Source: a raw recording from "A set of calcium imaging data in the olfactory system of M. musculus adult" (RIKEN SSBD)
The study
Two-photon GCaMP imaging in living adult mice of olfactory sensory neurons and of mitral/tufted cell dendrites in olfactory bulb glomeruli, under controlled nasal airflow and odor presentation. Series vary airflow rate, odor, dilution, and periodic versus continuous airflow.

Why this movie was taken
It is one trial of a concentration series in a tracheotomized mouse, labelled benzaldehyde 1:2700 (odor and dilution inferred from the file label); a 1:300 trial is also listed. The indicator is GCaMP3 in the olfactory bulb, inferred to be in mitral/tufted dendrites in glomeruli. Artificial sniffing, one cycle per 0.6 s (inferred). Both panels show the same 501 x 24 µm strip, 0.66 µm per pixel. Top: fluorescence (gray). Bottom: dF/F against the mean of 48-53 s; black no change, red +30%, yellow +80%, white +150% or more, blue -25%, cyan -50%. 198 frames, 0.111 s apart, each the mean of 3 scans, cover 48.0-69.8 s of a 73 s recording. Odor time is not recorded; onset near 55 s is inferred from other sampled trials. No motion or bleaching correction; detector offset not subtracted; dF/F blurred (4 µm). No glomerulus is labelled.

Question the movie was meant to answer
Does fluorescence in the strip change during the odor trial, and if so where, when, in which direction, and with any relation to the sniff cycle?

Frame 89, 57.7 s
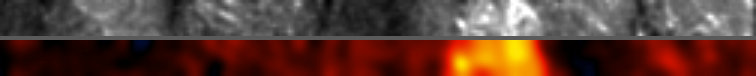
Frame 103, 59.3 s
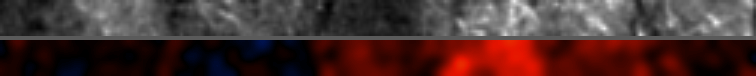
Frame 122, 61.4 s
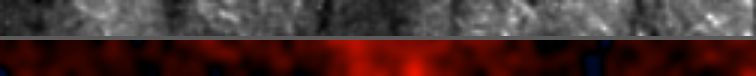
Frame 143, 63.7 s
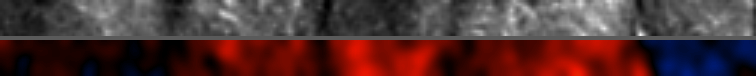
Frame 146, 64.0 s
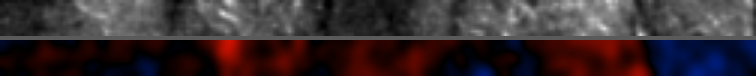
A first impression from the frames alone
Neighbour often dips when the near glomerulus peaks, suggesting cycle-by-cycle antagonism. During the plateau, sampled frames near the near glomerulus's peaks (56.6, 57.7, 59.7 s, and 58.5 s just after a peak) show a below-baseline patch in the neighbour at the same streaky dendrite. Frames near its troughs (58.0, 59.2-59.3, 61.1 s) show the neighbour mildly above baseline. The same opposition appears before odor at 51.1-51.7 s and after it at 67.9 s. The notes called the neighbour unpaced and its dips too small individually, but their timing may be systematic. Lateral inhibition through short-axon or periglomerular cells would fit (inference). At 59.0, 63.7, 64.4 and 68.6 s the two rise together, so any opposition is not fixed.

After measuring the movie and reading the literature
Apparent glomerular see-saw came from sparse still frames
Two neighbouring odor-processing units in a mouse's olfactory bulb seemed to brighten alternately in a handful of still frames, but measured over every frame of two trials the neighbour shows no regular dip when the other peaks, although a very small one cannot be excluded.

First, what is missing: no GABA block, one mouse, two trials, and processed 8-bit panels. The test that could be run, whether the neighbour falls when the near glomerulus peaks, came out against the claim.

The idea was that two adjacent glomeruli see-saw with the sniff cycle, as lateral inhibition might produce. The near glomerulus is strongly paced at 1.67 Hz. The neighbour has a large onset response, then irregular events near baseline, with 12% of its fast power at the sniff frequency in plateau against 89% in the near one.

In this movie the neighbour is below its local mean at 11 of 32 near peaks, its bright dendrite at 14 of 32; at 1:300, 8 and 9 of 17. Blue patches do exist at some quoted frames, but 59.7 s is next to a trough and 61.1 s lies in the odor offset. In plateau the phase-locked component is +0.006 (95% -0.007 to +0.020), and added opposition of 0.02 dF/F would have been detected there. Before and after odor the limits are looser.

Excerpting could have produced the finding. In 11 displayed frames the correlation is -0.52; in all 44 it is +0.10. The same frames taken one frame later give +0.52. Three-scan averaging leaves about 5.4 samples per cycle and is not the cause; blur, or spilled light, could hide a very small dip.

Against this reading: the displayed value lies in the 1.3% tail of random subsets; the dendrite is low at 5 of 8 plateau peaks; patches occur at 3 of 8 peaks and 2 of 8 troughs; one lag of 13 is marginally negative; and at 1:300 larger near cycles tend to go with a lower neighbour, not significantly.

The method does see pacing: the right-hand glomerulus follows the near one at r 0.96. At 1:300 the left-centre glomerulus is strongly phase-shifted, r -0.95 at a one-frame lag but -0.33 at zero lag. So differing phases occur in this strip, without showing inhibition.

A weak in-phase tendency appears before and after odor in peak averages, but zero-lag correlation supports it only after odor, and it may be spilled light. It does not repeat clearly at 1:300.

Chance in sparse stills is the best account (inference, 0.85). The nearest paper opened, PMC8059884, finds little evidence for lateral inhibition behind suppressed M/T calcium; PMC6367436 finds strong lateral inhibition scarce. The source paper could not be read. Nothing new remains.

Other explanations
1. Small inhibition masked by in-phase spilled or out-of-focus light. For: near's in-phase signal spreads to about column 186, and post-odor it stays 0.02-0.05 across much of the neighbour; subtracting 5% spill moves plateau r from about +0.17 to -0.05. Against: plateau columns 188-205 are about zero; no excess in 1:300 once near is silent is needed to explain anything. True spill is unmeasured. About 0.05.
2. Sniff-locked motion making streak patches. For: neighbour shift vs near r about -0.3 in plateau. Against: SD about 0.2 um, little agreement between regions along the strip; patch peak-minus-trough +0.015±0.013, not negative. About 0.1 as contributor.
3. Weak in-phase common drive. For: positive peak-triggered means pre and post, post r 0.44, events near the near peak's phase (R 0.64, n=12, p about 0.008). Against: pre phase-locked cosine +0.010 has an interval including zero; events show no preference at 1:300 (R 0.15, n=11, p 0.77); post neighbour still low at 6/13 peaks; spill has the same sign. About 0.4, compatible with the main explanation.
4. Saturation, repeated frames, drift: saturated fraction 0.0004, none repeated, high-pass used. Rejected.

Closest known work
Nearest opened: PMC8059884 (opened), glutamate plus calcium imaging of M/T dendrites; suppressive calcium responses nearly always came with suppressed glutamate input, little evidence for lateral or feedforward inhibition. Same compartment; differs in sensors and in not testing, in the passages read, a neighbouring pair cycle by cycle.
PMC6597857 (opened): artificial inhalation with GCaMP6f; inhalation-linked suppression in 8/93 mitral and 5/240 superficial tufted responses. Differs: cells, single-inhalation averages.
PMC6367436 (opened): strong lateral inhibition scarce, about 5% of surrounding glomeruli. Differs: optogenetics, spikes.
PMC3610170 (opened): sniff-burst signals in responding and non-responding areas. Differs: awake, wide field.
PMC11908152 (not opened, abstract): model with interglomerular normalization.
Left as new: nothing; a null for one pair in one mouse.

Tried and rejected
Peak-triggered averages with jittered triggers; cross-correlation at -6 to +6 frames with circular-shift null; phase regression with phase-randomised null and cycle bootstrap; added-antiphase power test; streak and lower-patch regions; column phase profile; cycle amplitude vs neighbour level; sub-pixel motion; spill subtraction; displayed-frame subset vs all frames, with frames dropped or shifted. With each displayed frame jittered by ±1, median r is -0.19 (95% -0.59 to +0.39). In the 1:300 post epoch 'dark' was the phase reference. One script failed, rerun as a check.

